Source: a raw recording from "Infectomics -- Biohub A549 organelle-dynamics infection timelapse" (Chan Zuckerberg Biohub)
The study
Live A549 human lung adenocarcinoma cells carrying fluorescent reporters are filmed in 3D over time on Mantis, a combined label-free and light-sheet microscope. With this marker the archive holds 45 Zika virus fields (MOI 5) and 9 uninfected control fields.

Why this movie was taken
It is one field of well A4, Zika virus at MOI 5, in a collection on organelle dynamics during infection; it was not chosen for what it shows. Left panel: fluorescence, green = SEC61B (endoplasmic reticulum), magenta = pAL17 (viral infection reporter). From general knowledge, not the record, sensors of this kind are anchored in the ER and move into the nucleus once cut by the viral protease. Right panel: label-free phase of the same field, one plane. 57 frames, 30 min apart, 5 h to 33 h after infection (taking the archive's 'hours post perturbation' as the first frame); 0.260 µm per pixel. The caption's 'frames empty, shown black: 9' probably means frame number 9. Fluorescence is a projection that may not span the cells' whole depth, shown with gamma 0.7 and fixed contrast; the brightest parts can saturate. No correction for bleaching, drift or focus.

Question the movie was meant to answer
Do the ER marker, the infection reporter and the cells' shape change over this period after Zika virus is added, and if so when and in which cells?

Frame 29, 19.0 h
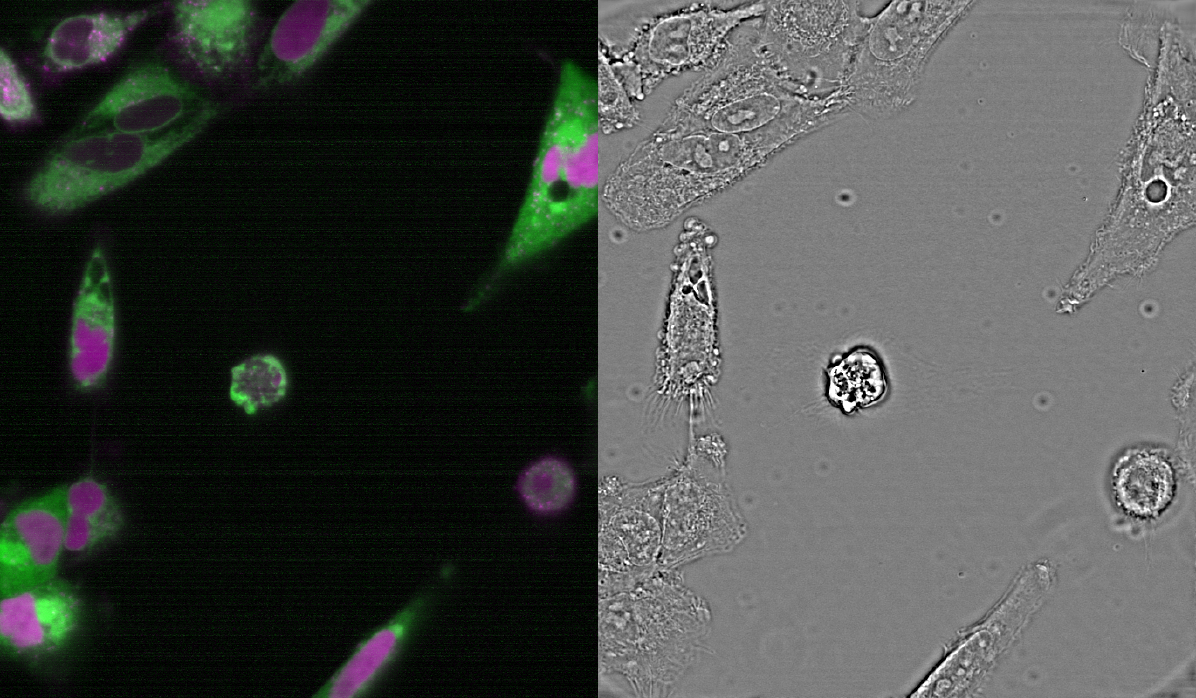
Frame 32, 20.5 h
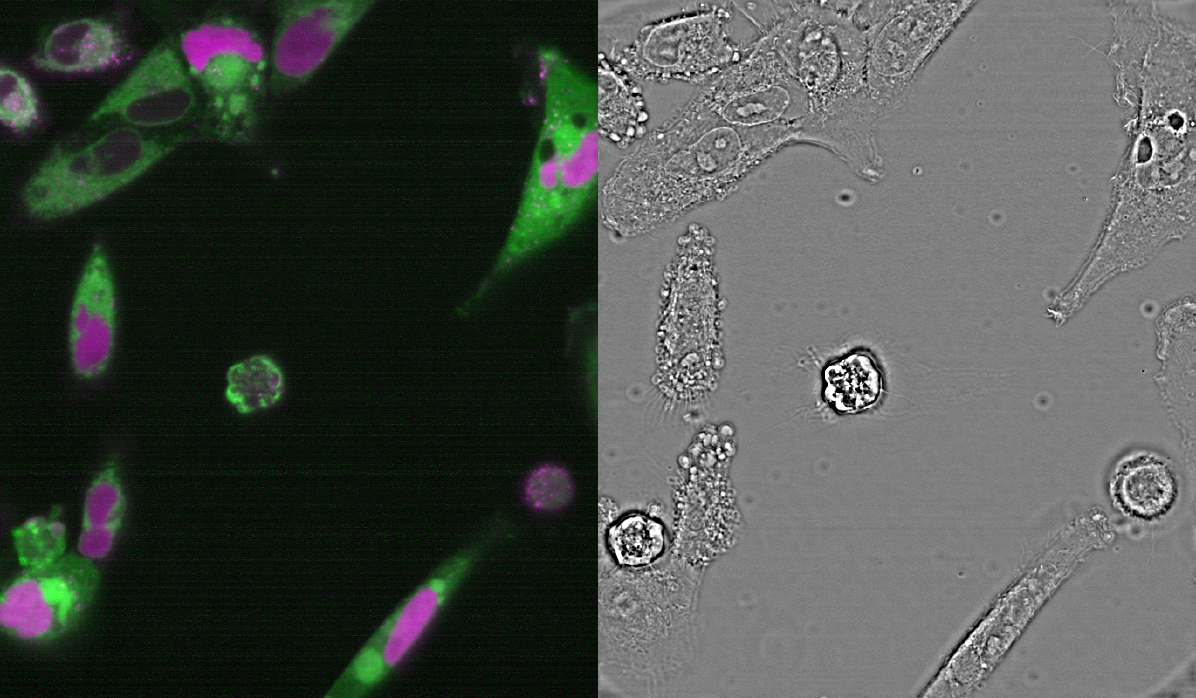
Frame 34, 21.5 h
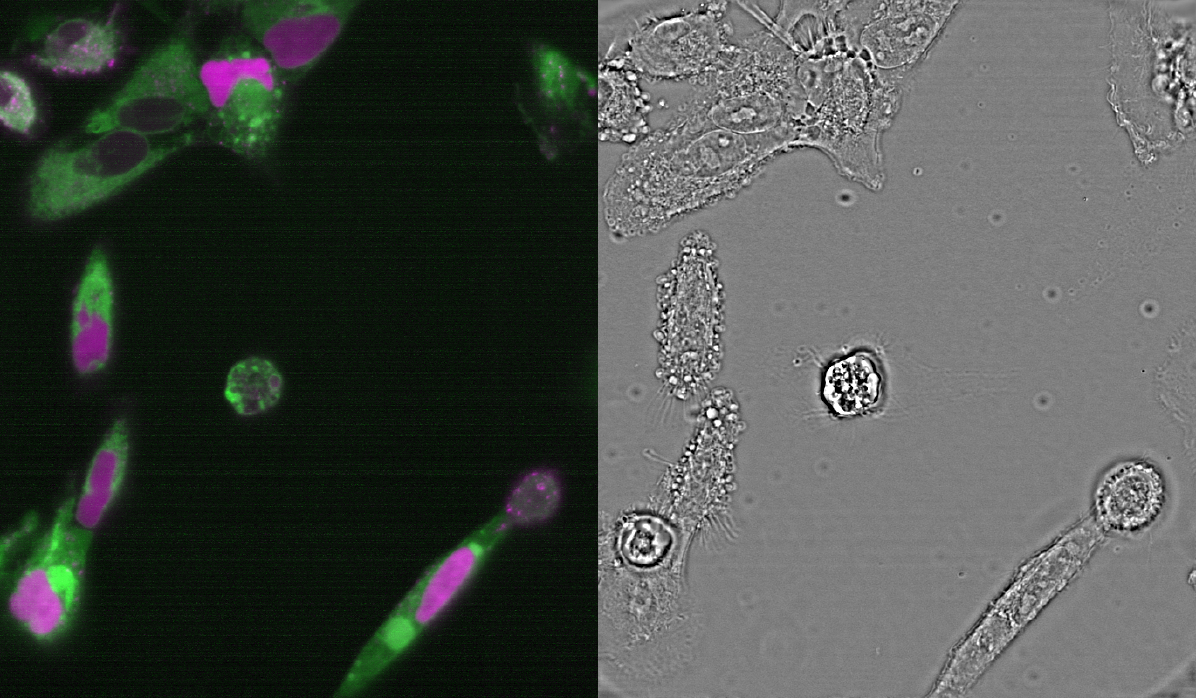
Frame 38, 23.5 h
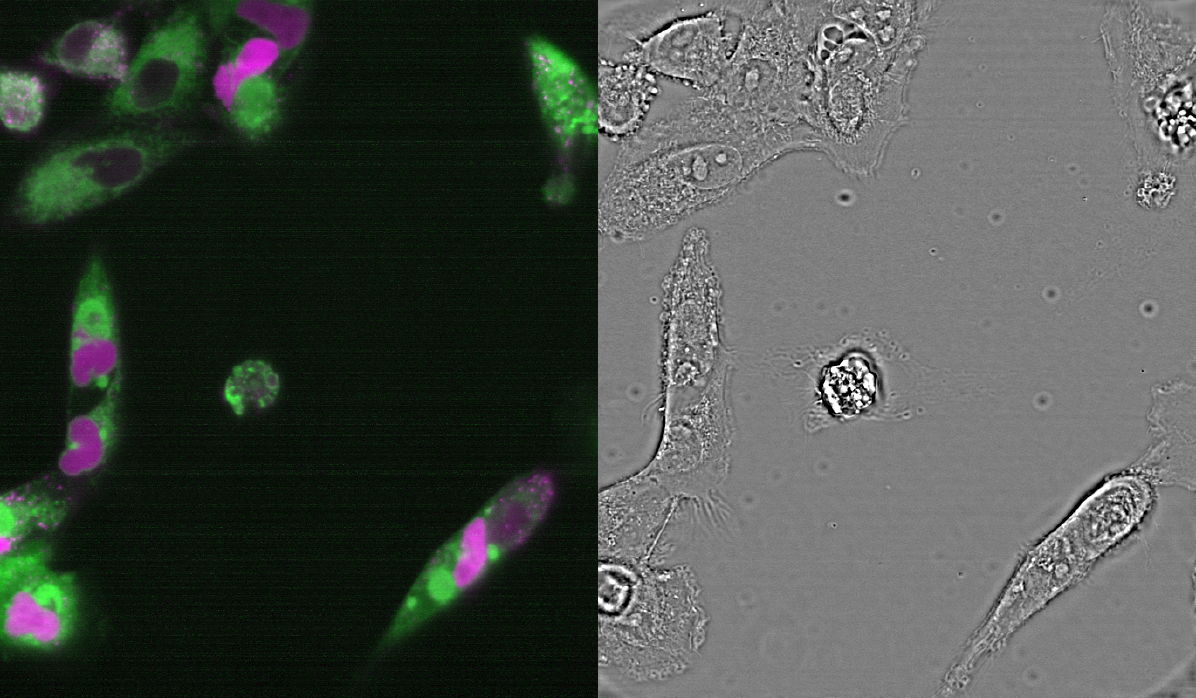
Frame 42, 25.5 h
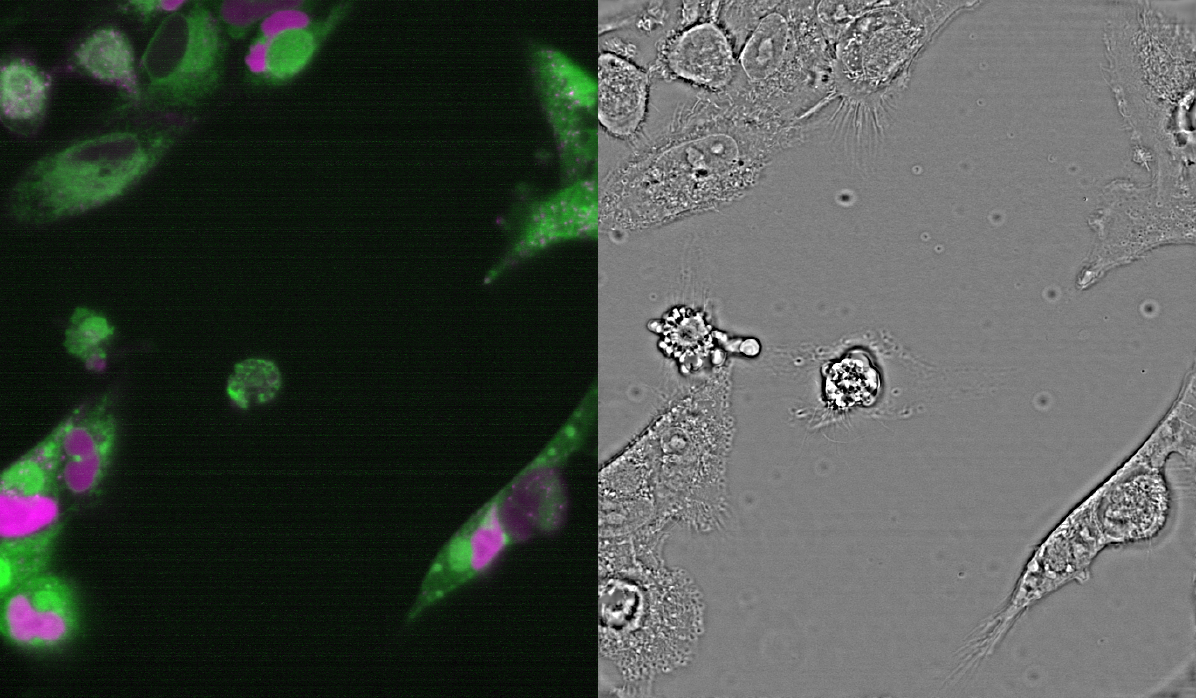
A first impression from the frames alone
Many SEC61B globules appear to coalesce into one large round mass that presses into the nucleus. Seen: several separate globules lie under the crescent nucleus at 20–21 h; they become fewer and more compact at 22.5–23.5 h, then one rounded mass by about 25.5 h as the nucleus is displaced. Inference: ER bodies are merging or being gathered at the cell centre, like organised smooth ER or viral membrane factories maturing from scattered sites. Known: membrane-anchored fluorescent proteins that self-associate can themselves stack ER, so virus-raised reporter expression could produce this without a viral compartment. The growth route, many to one, is a testable feature that a static image would miss.

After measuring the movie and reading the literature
Infected cells gather ER into one lump
In one Zika-infected cell, small bright clumps of the internal membrane network (the ER) disappear around a large lump that was already pressed against the nucleus, and in one of five other cells followed many clumps clearly became one, a behaviour already filmed and published for this virus.

The endoplasmic reticulum of A549 cells in Zika-treated wells condenses into bright bodies; the question was whether many become one.

In the named cell, not as described. When it comes into view a bright ER mass already fills the hollow of its crescent nucleus, ringed by smaller globules. Six separate globule bodies at 20.5 h become none by 22.5-23 h, while the mass stays the largest body. Whether it grows depends on the threshold, and total green nearby falls, so absorption is plausible but dissolution or focus loss remains possible. Nothing saturates. The nucleus becomes two-lobed beside the mass; cause is untested. The cell breaks up at 30 h.

Of six cells followed through sequences, one shows a clear many-to-one route. In field_B_4_fov7 four to seven bodies around a nucleus become one or two, and the largest goes from about 19 to about 50 µm² with summed signal of 15-22 thousand units throughout. That cell also contracted, and thirty-minute projections cannot separate fusion from packing or overlap. In the other five the mass came first or the route is unclear.

Association with virus is firmer. Globule density is about ten times higher in four of four Zika fields than in two of two controls, with some dead-cell fragments included. Large masses are seen in all four Zika fields and neither control by eye, but my automatic mass detector failed, firing at least as often in controls. The controls share one well.

The many-to-one cell has near-background reporter signal, which argues against reporter protein stacking the ER. The SEC61B tag is harder to exclude: reporter-poor green cells in Zika fields are already uneven by 5.5-10 h, more so than later. Late control regions are mostly even (1 of 19 region-frames above the cut), but they are few, and early ones are lacking. Infection of reporter-poor cells is assumed.

The best explanation is virus-associated ER concentration, about 75% likely. No viral stain exists here, so calling the bodies replication compartments is inference.

No paper accompanies the archive. The phenomenon is published: PMC10754076 filmed Zika-infected HeLa cells with another ER marker and described multisite clusters that merge and converge into perinuclear compartments of 50-300 µm², with viral proteins and dsRNA inside, and reported large and small clusters together before most small ones disappeared. What remains here is another cell line and marker, so interest is low.

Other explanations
1. SEC61B-tag stacking (organised smooth ER) in high expressers, helped or not by infection: about 15% as main cause. For: reporter-poor green cells are uneven from early on. Against: late reporter-poor control regions are above 2.5 in 0 of 12 and 1 of 7 region-frames, few cells and some only parts of cells; reporter-positive cells also form masses in Zika fields and not in controls by eye. Not settled without an untagged marker.
2. Reporter-driven stacking (first reader's alternative): about 3%. Against: mass formation in cells with near-background reporter; controls carry the reporter without masses.
3. Retraction or rounding: about 7%. For: measured cytoplasm in the field_B_4_fov7 cell shrinks from about 390 to 130 µm², partly because my search radius was reduced, and crowding alone could pack bodies together; the named cell later dies. Against: masses persist for hours in spread cells.
4. In the named cell, globules dissolve or leave focus and the mass is independent: about 35% for that cell; falling disc signal fits it.
5. Projection overlap: bodies at different depths lining up. Could make bodies look merged; less likely to hold for ten frames or more.

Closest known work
PMC10754076 (opened; Adv Sci 2023), nearest: live imaging of a stable ER marker (RR-mNeonGreen) in Zika-infected HeLa shows multisite ER clusters growing, merging, moving to the nucleus and converging into perinuclear 'main replication compartments' of 50-300 µm² (named cell: about 80-120 µm²) with NS proteins and dsRNA; cluster number falls as area rises; early on 'a few large perinuclear RCs and multiple small RCs' coexist and then 'most RCs disappeared', which matches the named cell; >80% of infected cells at 32 h; nocodazole has no effect; NS1-4B suffices. Captions of its Figures 2 and 3 say these are shown. Differs: HeLa, other marker, 2 min and 2 h intervals, viral stains. Left as new: A549 and SEC61B only; nuclear indentation did not appear in the passages I read.
PMC9640912 (opened): ER-anchored reporter in dengue-infected cells; perinuclear ER signal rises with infection; no coalescence in the passages read.
Abstracts only, not opened: PMC7708840 and PMC5915449, PMC11915877, PMC2737311.

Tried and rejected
A large-mass detector found as many or more objects in controls (417 and 392 summed) as in Zika fields (146-344). It marked ordinary perinuclear ER and was discarded, so control absence of masses rests on eye inspection, not on a count. A first version crashed. The globule detector counts some fragments of dead cells. Relative-threshold mass areas vary with core brightness; fixed thresholds replaced them. The reporter-poor region test was added in revision: late Zika against late control agreed with the reading, early Zika did not; regions are sometimes parts of cells and repeat the same cells across frames.

